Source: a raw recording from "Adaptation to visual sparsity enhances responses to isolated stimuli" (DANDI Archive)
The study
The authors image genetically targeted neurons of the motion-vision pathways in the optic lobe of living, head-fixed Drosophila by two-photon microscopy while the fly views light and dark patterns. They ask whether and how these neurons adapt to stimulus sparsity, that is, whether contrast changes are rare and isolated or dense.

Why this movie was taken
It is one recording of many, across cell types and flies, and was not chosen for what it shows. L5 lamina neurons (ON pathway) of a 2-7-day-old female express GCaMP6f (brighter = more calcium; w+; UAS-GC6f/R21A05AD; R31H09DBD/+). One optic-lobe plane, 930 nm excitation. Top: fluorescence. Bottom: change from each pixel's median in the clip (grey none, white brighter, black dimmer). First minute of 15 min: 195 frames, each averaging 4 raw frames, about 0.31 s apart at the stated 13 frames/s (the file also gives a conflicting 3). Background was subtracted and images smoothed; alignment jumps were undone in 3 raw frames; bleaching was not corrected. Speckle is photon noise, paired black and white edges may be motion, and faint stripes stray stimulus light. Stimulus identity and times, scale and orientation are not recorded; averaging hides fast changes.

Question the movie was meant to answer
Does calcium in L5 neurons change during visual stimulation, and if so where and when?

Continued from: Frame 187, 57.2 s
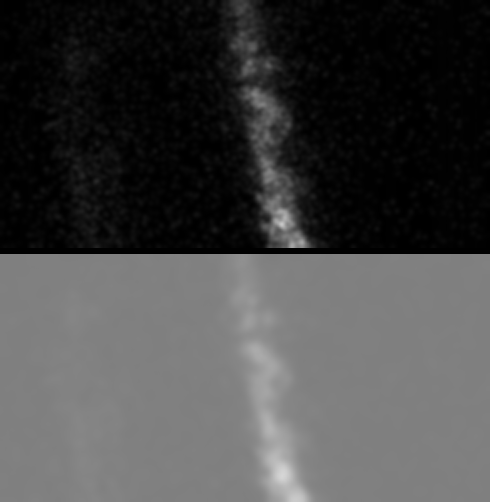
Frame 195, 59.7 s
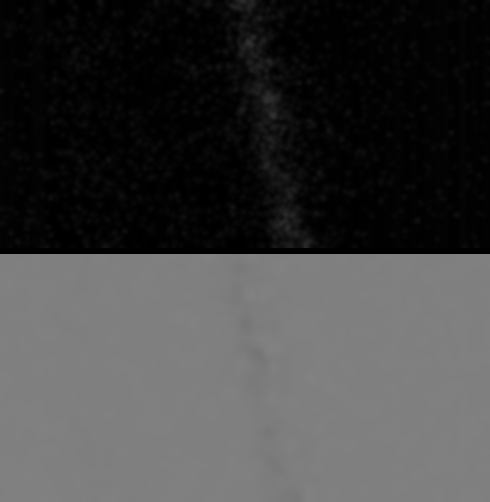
L5 terminals clear the calcium left by the fourth sweep and return to rest along the whole band. Roughly half of the gain present at 57.2 s is gone by 57.5 s, and the band is near median by 58.2 s, with a trace left in the last-recruited arbors. This again fits each column's drive ending in turn, then calcium extrusion and GCaMP6f unbinding. The second band fades too. From 58.5 to 59.7 s the main band lies slightly below median, with low background speckle and no new rise or OFF rebound; weak edges at 59.7 s suggest a small shift.

The median includes many active moments, so sitting below it is simply baseline and does not by itself show added L1 inhibition. That baseline is about where it was in the earlier quiet periods, so the minute's strong activity left neither lasting calcium nor obvious bleaching.

Over this minute, L5 calcium probably followed visual drive, first band-wide and later in ordered sweeps with weaker local activity around them. Without stimulus records, sparsity adaptation remains untested.

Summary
L5 neurons, one per visual column, carry ON signals into the medulla. In other work, light hyperpolarizes L1, which lowers its glutamate release and relieves L5 of inhibition. Here GCaMP6f reports calcium in a retinotopic band of L5 arbors, probably terminals in one medulla layer, with a weaker parallel band that is probably a second layer. After a small rise near 0.6 s, the whole band gained and lost calcium together seven times from 4.3 to 17.2 s, roughly every 2 s, with no weakening. From 18.5 to 24.0 s it rested, then rose weakly until 27.4 s. Calcium then swept along the columns in 0.5-0.8 s, at 28-29, 38-39, 46.5-47.1 and 56-57 s. The second and third sweeps ran opposite to the first and fourth, as expected if a bright edge or bar crossed the eye in different directions. Local rises surrounded them: at one end at 30.2-30.5 and 36.6-36.9 s, mid-band at 45.8 s, and patchily from 53.2 to 55.7 s. Between episodes calcium returned to baseline, including at 59.7 s.

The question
Largely yes. L5 calcium clearly changes: strong rises recur along the main band, too large and too ordered to be displacement or bleaching. The 12.6 s frame shows band-wide activity; 46.5 s shows a sweep starting at one end, completed by 47.1 s; 59.7 s shows rest. The second band responds too, most clearly during the four sweeps. That visual stimulation causes these changes is very likely though still inferred. Background speckle, probably stray display light, returned before the full early rises (10.2 then 10.5 s) and was modestly raised around every sweep. A recording from another L5 fly in this dataset shows seven pulses and four later episodes on nearly the same timetable, which points to the stimulus program rather than spontaneous activity. Without stimulus records, exact latency, contrast polarity and adaptation to sparsity cannot be determined.

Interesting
First, L5 calcium fell while speckle persisted undiminished (4.9, 10.8, 15.1 and 16.9 s). This could mean transient ON signalling, inherited from L1 or shaped by local inhibition. I am moderately sure; recording the display with a photodiode and presenting long light steps, with L1 silenced or glutamate receptors blocked, would test it.

Second, the second band was up to about twice as strong in the sweeps as in the band-wide responses, although the main band was about equally strong in both. It led the main band by about half a second in the first sweep, lagged by about as much in the reversed second, and kept step in the third and fourth. The plane probably cuts different columns in each layer, and the last two sweeps probably moved along another axis. Layer-specific suppression by wide-field light could explain the strength. My confidence is low for suppression, moderate for the column offset. Volumetric imaging with a structural marker and mapped receptive fields, comparing spots with full fields, would separate these.

Third, the same end of the band gave a separate local rise about 1.6 s after it took part in the first sweep and another about 1.6 s before it led the second. A pattern with two bright features, shown in opposite directions, would produce this mirror image; spontaneous local activity is less likely, with moderate confidence. Repeating identical sweeps in both directions would show whether these events follow the stimulus or the column.

